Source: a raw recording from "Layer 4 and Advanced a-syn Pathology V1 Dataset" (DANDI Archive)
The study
Alpha-synuclein preformed fibrils, which seed Lewy-like aggregates, were injected into mouse primary visual cortex (V1). Neuronal calcium was then imaged in vivo, in layer 4 at 3-6 months and in another mouse line at an advanced stage.

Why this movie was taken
It is one of many recordings collected to follow V1 activity after injection; nobody chose it for what it shows. It is a visual stimulation run (DG, read as drifting gratings) in live Scnn1a-Cre:GCaMP8s mouse 1459, 3 months after injection. Whether this mouse got fibrils or was a control is not stated. Two-photon imaging; GCaMP8s, mainly in layer 4 excitatory neurons, brightens when they fire and does not label aggregates. Left: fluorescence, fixed contrast. Right: same field, dF/F above each pixel's 30th percentile, 0% (black) to +70% (white); fine speckle is noise and embossed edges are tissue motion. Raw rate 10 Hz, 4 frames averaged, so 0.4 s per movie frame; brief events are blurred. The clip covers 59.6 s (raw frames 180-779 of 1500), rigidly aligned and smoothed. Stimulus times and scale are not recorded; orientation may be rotated or mirrored.

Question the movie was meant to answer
How active are the labelled V1 neurons during a visual stimulation run, and where and when does their fluorescence change?

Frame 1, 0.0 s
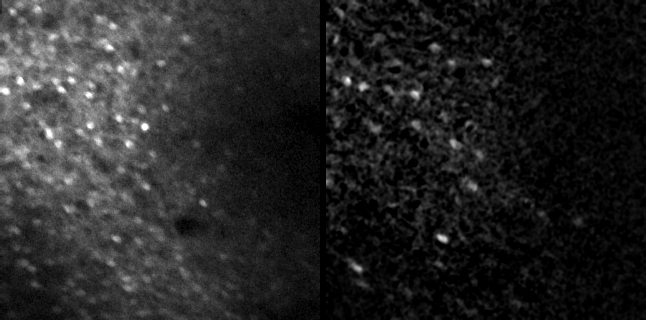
The labelled cells are mainly layer 4 excitatory neurons of mouse V1, the main cortical target of visual input from the thalamus. From other work, a drifting grating drives thalamic axons onto these cells, and recurrent excitation and local inhibition help decide which of them fire. Each spike opens voltage-gated calcium channels; the calcium binds GCaMP8s, which brightens, then dims as pumps clear it. Alpha-synuclein is normally a presynaptic protein, and fibril seeds can template its aggregation, so the study asks whether that disturbs such activity. This recording alone cannot answer that, since this mouse's treatment is not given.

At the start, activity is sparse and spread among individual cells: roughly a dozen soma-sized spots stand above their own baselines. Most lie in the densely labelled tissue; one strong neuron and a motion-smeared cluster of active neighbours lie in the sparser lower tissue. Many other cells stay near baseline. The raised neurons have probably fired within the last second or so. Several bright somata show little dF/F, so resting brightness partly reflects indicator level. The haze between somata is probably dendrites and axons plus out-of-focus light. The rounded dark gap is probably a vessel. Tissue beyond the labelled margin is dim, perhaps from weak expression or shadowing, so its darkness cannot be read as silence.

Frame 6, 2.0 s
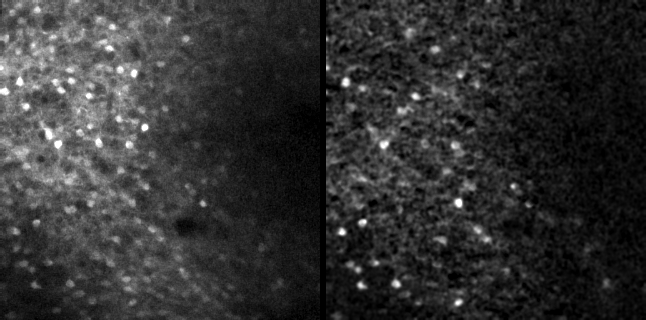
The active group of layer 4 neurons changes membership within two seconds, and from about 1.2 s activity also becomes broader. The strongly active soma in the lower part of the labelled tissue begins to fade by 2.0 s, as its firing slows and calcium is cleared, while others, including one above and left of the vessel, climb over successive frames, and several near the lower edge join by 2.0 s. Another neuron immediately left of the vessel flares at 1.6 s and is already falling at 2.0 s. A few upper neurons stay raised throughout; GCaMP8s typically falls within about a second after a brief burst, so they probably kept firing.

The haze between somata also rises by roughly a tenth across the labelled tissue, consistent with calcium entering many dendrites and axons as shared input increases. In layer 2/3 of mouse V1, such neuropil responds reliably to drifting gratings and is coherent over at least 200 micrometres [PMC5519560]. A grating onset or an arousal change could do this here, but stimulus times are missing, and slight tissue motion may add to the haze.

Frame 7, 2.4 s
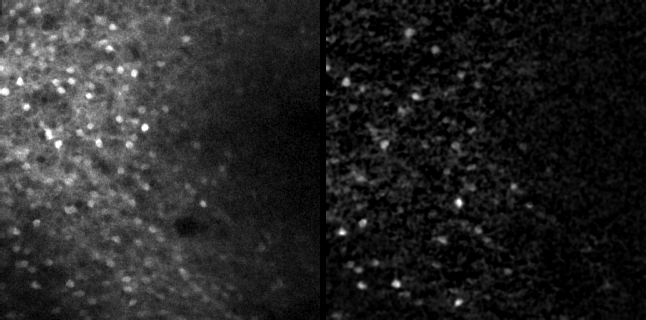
The broad rise in the haze reverses within one 0.4 s frame, leaving a sparse set of active layer 4 neurons. Many somata in the upper labelled tissue dim together, which would fit a brief shared drive ending and calcium being pumped out. However, fluorescence falls in the dim tissue beyond the labelled margin too. That tissue may still hold labelled processes or collect scattered light from its neighbours, or part of the drop may be a field-wide brightness change. A focus shift is less likely, because cell outlines stay as sharp and as well aligned as before.

Individual cells still differ against that common fall. The soma above and left of the vessel and several near the lower edge stay strongly raised, probably because they are still firing or fired very recently. One neuron near the top stands out more clearly as its surroundings darken, though it had been climbing since about 0.8 s and is not newly driven. Such selective behaviour is expected of V1 cells with different tuning, but without stimulus times that remains a guess.

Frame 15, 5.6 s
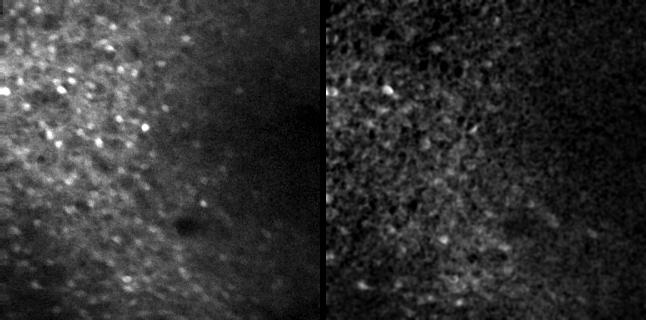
The layer 4 population passes from a lull into a second broad rise, which probably mixes neuronal activity with tissue movement. The soma left of the vessel, still strong at 2.8 s, fades steadily to near baseline by 4.4 s, as expected when firing falls and calcium is pumped out. By then only scattered neurons stay weakly raised, including one in the upper labelled tissue.

By 5.2 s the haze rises across the labelled tissue, and it strengthens by 5.6 s, especially below and left of the vessel. Shared input or arousal could load many fine processes with calcium. Yet several upper somata lose brightness and contrast at the same time, leaving dark spots in dF/F, and the dim margin also rises, so a shift in focal depth, perhaps from the mouse moving, is at least as likely.

One upper neuron brightens sharply between 5.2 and 5.6 s, well above this common change, so it probably fired a burst, although movement may exaggerate its size.

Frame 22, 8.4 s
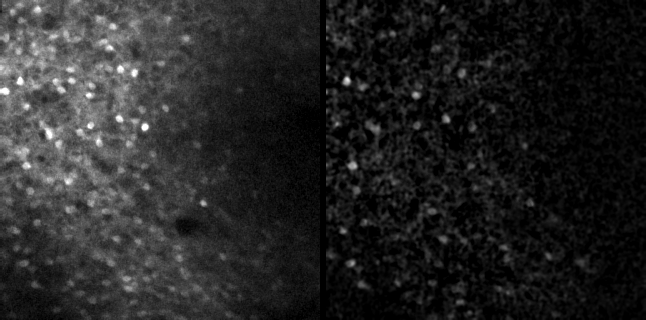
The layer 4 population leaves the broad rise and settles into sparse firing that recruits cells one after another. The upper neuron that flared at 5.6 s fades over 6.0-6.4 s and is near baseline by 7.6 s, much as calcium clearance after a burst would predict. At 6.4 s many upper somata brighten together, including two adjacent neurons, while the haze between them collapses. A brief shared drive could do this, but the image pattern also changes abruptly in that frame, so tissue movement probably carried cells into focus. From 6.8 to 7.2 s the somata soften without any sideways shift and their signals sink into a uniform haze, as a small change in focal depth would produce, so that dip is not evidence of silence.

The later activity is more convincing because the image is sharper again. One neuron near the labelled tissue's outer edge stays strong from 7.6 to 8.4 s, probably through continued firing; an upper cell joins at 8.0 s, and several others climb by 8.4 s against quiet haze. Such staggered recruitment suggests differing tuning or local input, rather than one synchronous event.

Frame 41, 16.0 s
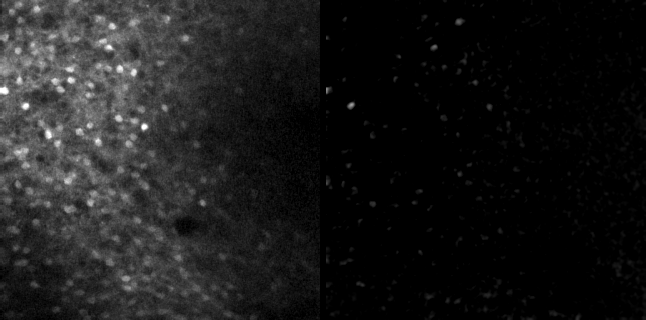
Layer 4 neurons take turns being strongly active while the surrounding haze rises and falls. By 9.6 s two neurons in the sparser lower tissue flare together; one is near baseline by 10.8 s, but its neighbour stays strong and then weakens by 12.0 s, suggesting a longer burst. One neuron near the labelled margin brightens sharply by 10.0 s and a second by 10.8 s, in raw fluorescence too; both fade substantially by 12.0 s, fitting bursts of a second or two followed by calcium clearance.

By 13.6 s activity has passed to a neuron near the outer edge and one near the top. Both remain raised at 14.8 and 16.0 s, outlasting a single brief GCaMP8s transient, so they probably kept firing. Different tuning could produce this handover, but so could spontaneous activity.

The haze sinks to its lowest level so far at 12.4-12.8 s, rises briefly at 14.0 s and is low again at 16.0 s. In these troughs the image stays sharp and well aligned, so defocus does not explain them; reduced shared activity or a field-wide brightness change could. The haze peaks at 2.0, 6.0, 9.6 and 14.0 s come about four seconds apart, which hints at a repeating drive such as a stimulus cycle. Black dF/F means only at or below baseline, not silence.

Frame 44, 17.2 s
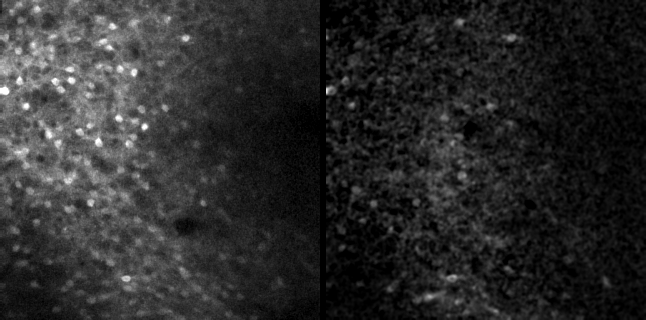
The layer 4 population stays sparse until 16.8 s, then undergoes another abrupt broad rise within one 0.4 s frame, three to four seconds after the previous one. The haze strengthens most in the middle and lower labelled tissue, above and left of the vessel. In proportion the dim margin brightens almost as much, so a field-wide brightness change may contribute, but the uneven rise within the labelled tissue fits calcium entering many dendrites and axons under shared drive, perhaps from a grating onset or arousal. One resting-bright soma near the labelled margin now looks like a dark spot in dF/F. Its own brightness has hardly changed; it stands out because its surroundings rose and it did not, so it is a neuron not recruited rather than a sign of displacement. Signals near the lower edge look smeared, so some movement is likely there.

Some neurons exceed this background. An upper neuron near the margin and one near the lower edge brighten in raw fluorescence too, so they probably fired. The outer-edge neuron active since 13.6 s keeps a moderate signal through the trough and the new rise, about half its peak, which suggests slower but continuing activity.

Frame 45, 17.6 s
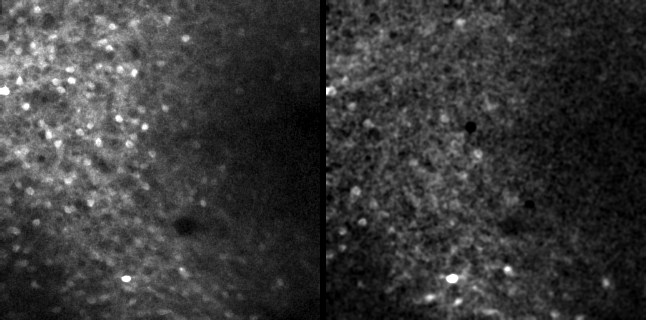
The broad rise spreads through the labelled layer 4 tissue, and one neuron near the lower edge now dominates. That cell, only moderately raised at 17.2 s, flares within 0.4 s in raw fluorescence as well, far beyond the rise around it, so it probably fired a strong burst. A smaller neighbour toward the vessel brightens too.

The haze, strongest in the middle and lower tissue before, now also climbs in the upper tissue and is about a quarter above its level at 16.8 s. Arousal or stimulus-driven input could be loading many dendrites and axons with calcium. The dim margin rises in nearly the same proportion, so a field-wide brightness change cannot be excluded. Focus displacement explains less: the image stays well aligned and most somata keep their contrast. The resting-bright marginal soma is still a sharp dark spot in dF/F because its own brightness stays flat, and another soma above the vessel also stays at or below baseline. Cells that do not share the rise argue against a purely uniform brightening.

Several somata emerge across the labelled tissue and have probably begun to fire. The upper marginal neuron sinks into the rising haze, so its earlier brightening was brief.

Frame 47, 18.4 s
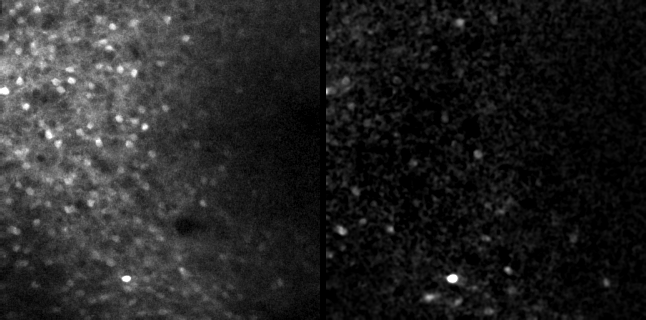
The broad rise in the layer 4 tissue collapses, leaving a few individually active neurons. The haze weakens only slightly at 18.0 s, then drops almost everywhere by 18.4 s. Shared drive ending, with calcium being pumped out of many dendrites and axons, could do this, and the last step of about a tenth within 0.4 s is not too fast for GCaMP8s to follow in part. The dim margin falls too, so a field-wide brightness change may contribute; the cells stay sharp and in register, so focus probably does not.

The dominant neuron near the lower edge stays very strong through this common fall, so its signal is largely its own: either it kept firing or calcium from its burst has not yet cleared. Because its dF/F reaches the display limit, a partial decay could be hidden. Its neighbour toward the vessel weakens, consistent with a shorter burst.

A neuron near the outer edge, below mid-tissue, brightens by 18.0 s and remains raised, so it was probably newly driven as the wider signal receded. A few central somata persist weakly.

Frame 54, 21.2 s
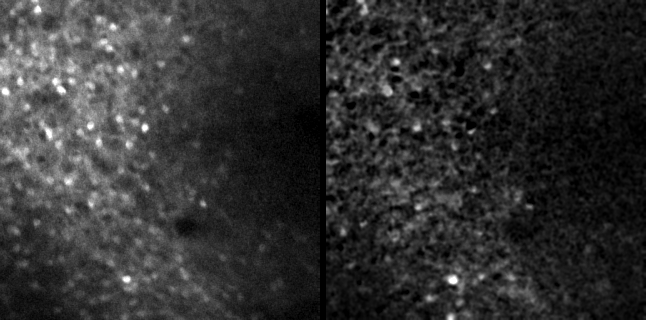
The dominant layer 4 neuron near the lower edge keeps firing strongly while the tissue around it makes its largest movement so far. Its raw fluorescence and dF/F stay at or close to the display limit in every frame through 21.2 s. That far outlasts a brief GCaMP8s transient, so it has probably been firing repeatedly for about four seconds; the limit could hide changes in its rate. A nearby cell, already raised since 17.2 s, flares at 19.6-20.4 s and fades by 20.8 s, as a burst would, although movement may exaggerate it.

At 19.6 s the whole image changes abruptly and softens, as when the brain shifts in depth during a body movement. By 20.0 s many spots stand across the upper and outer tissue while the intervening haze and dim margin turn black. Synchronous firing is possible, but cells carried into the focal plane are the likelier cause. The haze then rebuilds to 21.2 s, perhaps including shared input, yet several resting-bright somata dim beside new bright ones, suggesting the tissue has not fully returned. A mid-tissue neuron, raised at 20.8 and 21.2 s and brighter in raw fluorescence, is a better candidate for new firing.

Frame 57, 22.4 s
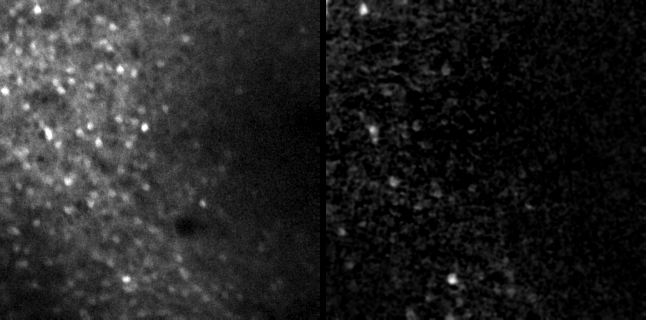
The layer 4 population returns from the broad rise to sparse firing, with a few neurons handing over activity. The haze persists through 22.0 s, then drops by 22.4 s. The embossed texture and the dark spot at the resting-bright marginal soma had mostly eased by 22.0 s, so displacement alone may not explain the remaining haze; shared calcium entry could contribute. The dim margin falls in that last step too while the cells stay as sharp as before, which fits either the end of a shared signal or a field-wide brightness change better than a focus shift.

The mid-tissue neuron active since 20.8 s fades after 22.0 s, fitting a short burst. Two neurons nearer the outer edge peak at 22.0 s, in the steadier image, and weaken by 22.4 s, so they probably fired briefly. The neuron near the top strengthens as its surroundings darken, suggesting new firing. The dominant lower neuron remains near the display limit to 22.0 s and weakens only partly by 22.4 s, so its long run of firing may be starting to ease.

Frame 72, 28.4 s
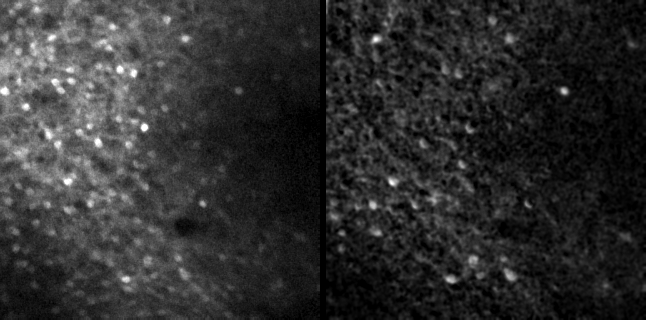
The layer 4 population hands activity to new neurons, then enters another movement-affected broad rise. The dominant lower neuron is still strong at 23.2 s and weak by 24.4 s. It regains only part of its signal as the haze recovers at 25.6 s, so its prolonged firing has probably subsided and its calcium been cleared; by 28.4 s it brightens again. A neuron near the labelled margin flares at 22.8-23.2 s and is weak by 24.4 s, fitting a brief burst. From 23.6 to 24.8 s nearly the whole field, dim margin included, lies at or below baseline while the cells stay in register. Defocus therefore does not explain the trough; a lull in shared activity could, but bright somata dim in proportion too, so a field-wide brightness change is just as possible.

Two neurons near the outer edge are bright at 25.6 s, then decline through 26.4 and 27.2 s; this slow fall suggests tapering firing.

By 28.4 s the haze rises with crescent-shaped somata, indicating displacement. An isolated cell in the dim tissue brightens in raw fluorescence too: it probably fired, though refocusing could contribute, supporting the warning that dim tissue is not necessarily silent.

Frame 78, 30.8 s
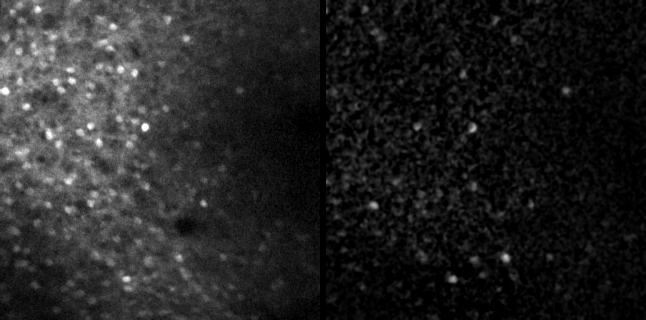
The layer 4 population winds down from the broad rise to a few persistently active neurons. The isolated cell in the dim tissue stays strong through 29.2 s, then fades stepwise to weak by 30.8 s. A plateau that outlasts one brief GCaMP8s transient suggests repeated firing that stopped, after which calcium was cleared; the sustained signal makes refocusing alone a less likely cause.

A mid-tissue soma fades sooner, by 29.6 s, while a neuron near the outer edge below it remains raised throughout, so shared drive cannot explain them all. One cell near the lower edge dips at 29.6 s and recovers, while a neighbour toward the vessel strengthens by 30.8 s and was probably newly driven. An upper marginal neuron flares at 29.2 s and largely fades by 29.6 s, fitting a short burst or movement.

The haze thins unevenly from 29.6 s and is low by 30.8 s, consistent with waning shared input and settling tissue. The resting-bright marginal soma shows a ring, then a one-sided signal, so residual displacement may mimic firing there.

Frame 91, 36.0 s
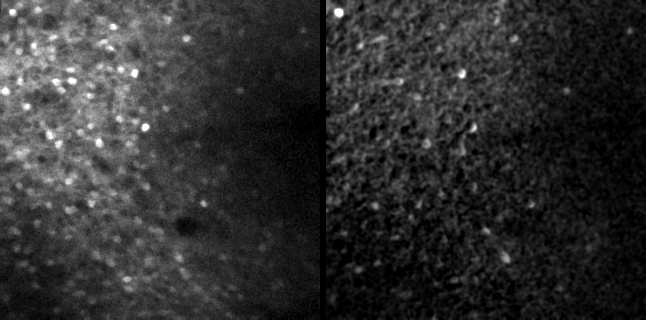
The layer 4 population stays mostly sparse, with different neurons taking brief turns, then enters another movement-affected broad rise. At 31.2 s the whole field, dim margin included, falls to or below baseline while the cells are still sharp and aligned; the image softens only at 31.6 s. The fall therefore began without defocus and could be waning shared activity or a field-wide brightness change, and it does not prove collective silence. A separate movement blurs the field at 32.8 s.

A neuron near the lower outer corner brightens by 32.4 s, stays raised through 34.4 s and is faint by 35.2 s, which suggests repeated firing followed by calcium clearance. An upper neuron near the margin peaks at 33.6-34.0 s, in raw fluorescence too, and weakens within a second, as after a short burst.

By 35.6-36.0 s haze rises mainly in the upper tissue. Shared input may contribute, and the lower tissue hardly joins, which argues against uniform brightening, but embossed texture indicates displacement too. A neuron at the top outer corner flares by 35.6 s in raw fluorescence as well and probably fired; an upper marginal cell brightens too, less conclusively.

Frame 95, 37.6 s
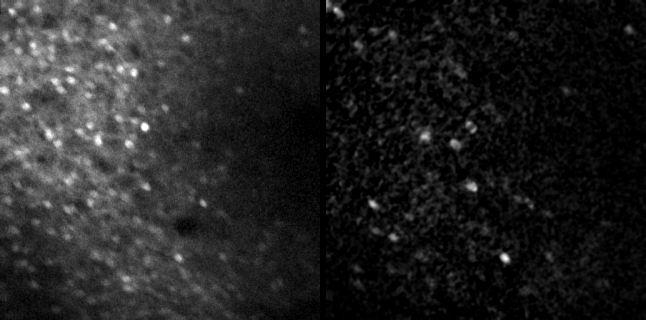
The layer 4 population comes out of the broad rise with a small, spatially mixed group of neurons active. By 36.8 s several mid-tissue somata stand out together. Two of them, one beside the resting-bright marginal soma and one nearer the vessel, brighten in raw fluorescence and remain raised at 37.6 s as the haze collapses. They probably fired, perhaps under partly shared input, although settling tissue may sharpen their onset. A neuron just below the vessel, raised since about 35.6 s, strengthens through 36.8-37.2 s and stays bright, outlasting a brief transient, so it probably kept firing.

Other cells weaken. The neuron at the top outer corner holds strong until 37.2 s, then dims at 37.6 s, when the image also softens, so this may be a pause in firing or partly blur. The upper marginal cell weakens by more than half with the haze, so its earlier brightening may owe something to displacement. The resting-bright marginal soma again shows a crescent, then a ring, so its signal is poor evidence of firing. A distant cell in the dim tissue rises modestly, probably with some activity.

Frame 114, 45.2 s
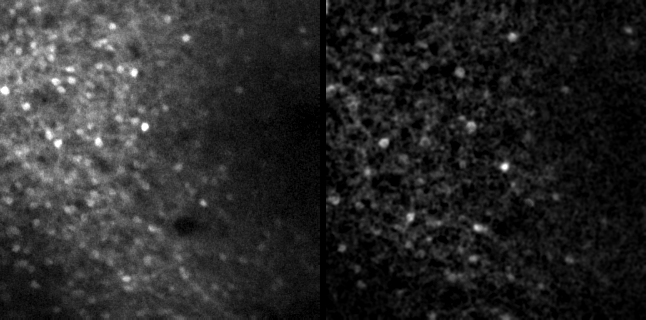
The layer 4 population falls from scattered activity into a long lull, then enters another broad rise with a mostly different set of active neurons. At 38.8 s the neuron below the vessel is still strong and the soma immediately left of the vessel has flared. By 40.0 s the first is weak and the second near baseline, fitting bursts ending and calcium being cleared. The lull is broken at 40.8 s by tissue movement, when many upper spots appear over blackened haze. At 41.6 s the cells are sharp and in register again, yet the haze and dim margin remain low, so defocus does not explain that frame; reduced shared activity or a field-wide brightness change could.

By 44.0 s the haze rises mainly in the labelled tissue, perhaps with shared input, but the image softens and the resting-bright marginal soma forms a crescent, showing displacement. A lower-edge neuron brightens in raw fluorescence too by 43.6-44.4 s, then weakens by 45.2 s, consistent with a short burst. A neuron directly above the vessel climbs from 44.4 to 45.2 s, also in raw fluorescence, and probably fired. The soma left of the vessel returns, suggesting intermittent firing; a repeated stimulus or spontaneous activity could produce that.

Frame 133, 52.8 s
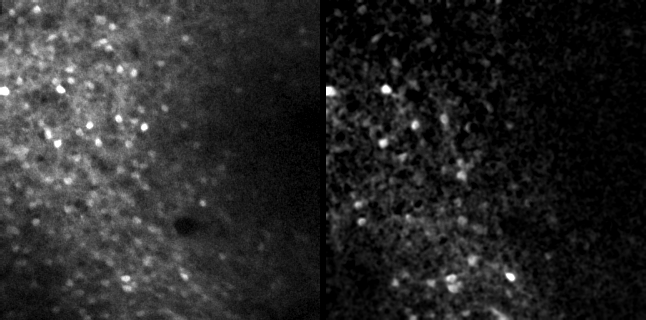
The layer 4 population shifts from a persistent group of active neurons to a largely different one by 52.8 s, but a lasting tissue displacement at 52.0 s accounts for part of the handover. Haze peaks again at 45.6 and 50.0 s. An upper neuron near the labelled margin flares at 45.6 s and stays very bright through 51.6 s, about six seconds, so it probably fired repeatedly. The neuron directly above the vessel and the soma left of it weaken by 47.6 s, recover by 49.6 s and then weaken again. The near-black field at 47.6 s includes the dim margin, so it is poor evidence of silence.

Between 51.6 and 52.0 s the upper neuron, the one above the vessel, an outer-edge cell and the isolated cell in dim tissue all lose most of their signal within one frame as the image pattern jumps and does not return by 52.8 s. A change of imaged plane explains this better than all of them falling silent together.

By 52.8 s several upper and mid-tissue neurons and a lower-edge group have brightened. Some keep climbing after the jump, so firing probably contributes, perhaps to a new stimulus; others may only have come into focus. Lower haze rises while upper haze does not, which argues against uniform brightening. One mid-tissue neuron stays raised throughout, so the handover is incomplete.

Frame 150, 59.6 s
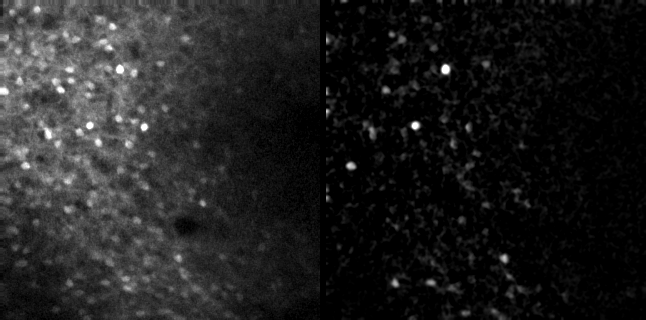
The layer 4 population ends the clip with sparse firing, as most of the group active at 52.8 s drops out and a few neurons take over. The lower-edge pair fades by 55.2 s and is weak by 56.0 s, while the neuron nearer the vessel weakens more slowly and is faint by 59.6 s, suggesting shorter and longer bursts followed by calcium clearance.

An upper neuron near the margin flares to the display limit at 55.6-56.0 s, dips at 57.2-58.0 s and is strong again at 58.4-59.6 s, so it probably fired in separate bursts. It is a neighbour of the one that had dominated until 51.6 s, and had shown little activity until now. A mid-tissue neuron flares with it at 55.6-56.0 s. Another upper cell fades by 56.0 s, returns at 57.2 s and weakens again. One mid-tissue neuron stays raised in every frame, and an outer-edge cell joins by 59.6 s, along with several lower neurons, including the one just below the vessel. Such differing time courses argue against one shared drive setting everyone's activity, although stimulus tuning cannot be tested here.

The haze rises around 53.6 and 57.2 s include the dim margin, and the latter brings softened texture, so movement may contribute. At 55.6 s haze rises mainly in the upper tissue while the margin stays low, a better candidate for shared local activity.

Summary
Layer 4 neurons in mouse V1 receive thalamic input and excite one another. When they fire, calcium enters and brightens GCaMP8s; clearance dims it. Here activity was mostly sparse, and its membership kept changing: of about 200 sites that brightened at some time, typically six stood clearly above their surroundings at once. By 8.4 s neurons were being recruited one after another. A lower-edge neuron dominated from 17.6 to about 23.2 s, probably through repeated firing. A cell in the dim tissue fired around 28.4-29.2 s, and a mixed group followed at 36.0-38.8 s. An upper marginal neuron was very bright from 45.6 to 51.6 s. A largely different group was visible by 52.8 s, partly because the tissue shifted at 52.0 s and stayed shifted. At 59.6 s another upper neuron, a mid-tissue and an outer-edge neuron were strongest, with several lower neurons also raised, including one just below the vessel.

Broad haze rises peaked near 2.0, 6.0, 9.6, 14.0, 17.6, 21.2, 28.4, 36.0, 45.6 and 50.0 s and followed a cycle of about 4.0 s, with some beats weak or missing. They may report shared, possibly stimulus-locked, input. Large tissue movements came at 19.6, 32.8, 40.8 and 52.0 s. The troughs at 12.4-12.8, 16.0 and 24.4 s were not out of focus, but they are not proof of silence either.

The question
Partly answered. The movie shows where and when many somata brighten: activity is sparse, mostly within the densely labelled tissue, and usually individual rather than collective. The clearest evidence is in the steadiest stretch, about 11-19 s, at 58.4-59.6 s, and in cells that also brighten in raw fluorescence, such as the lower-edge neuron at 17.6-23.2 s. Firing rates and the true active fraction are not established, because 0.4 s averaging blurs bursts, dF/F saturates at +70% and movement can mimic activity. Without stimulus times, visual responses cannot be separated from spontaneous activity, and no effect of fibrils can be judged.

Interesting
1. The field-wide signal repeats about every 4.0 s, and so does the signal in four other recordings checked, including two other mice; image displacement does not. A stimulus cycle driving neuropil would fit, since V1 neuropil responds reliably to drifting gratings [PMC5519560]. The rise is about the same fraction in bright and dim tissue, so a periodic change in brightness is the main alternative; a constant leak of screen light is not, because it would add equally everywhere. Confidence is high in the period, moderate in a stimulus origin. Recover the stimulus log, image with the screen covered, and add a calcium-insensitive fluorophore.

2. Some neurons recur: the outer-edge cell at 8.4 and 59.6 s, and one below the vessel at 36.0 and 59.6 s. They might share a preferred stimulus or be especially excitable. Confidence is fairly high that the cells are the same, low on cause. Track matched somata across repeated gratings and grey-screen periods.

3. Two neurons, near the lower edge and near the upper margin, each stayed bright for about six seconds while others changed. This could reflect strong tuning, recurrent excitation or abnormal excitability; in somatosensory cortex, striatal fibril seeding raised whisking-related activity [PMC8643497]. The upper cell's abrupt end coincides with tissue movement. Confidence is fairly high in prolonged activity, low in mechanism. Test with faster imaging, targeted electrical recording, and comparison of fibril-injected and control mice, with aggregates mapped afterwards.

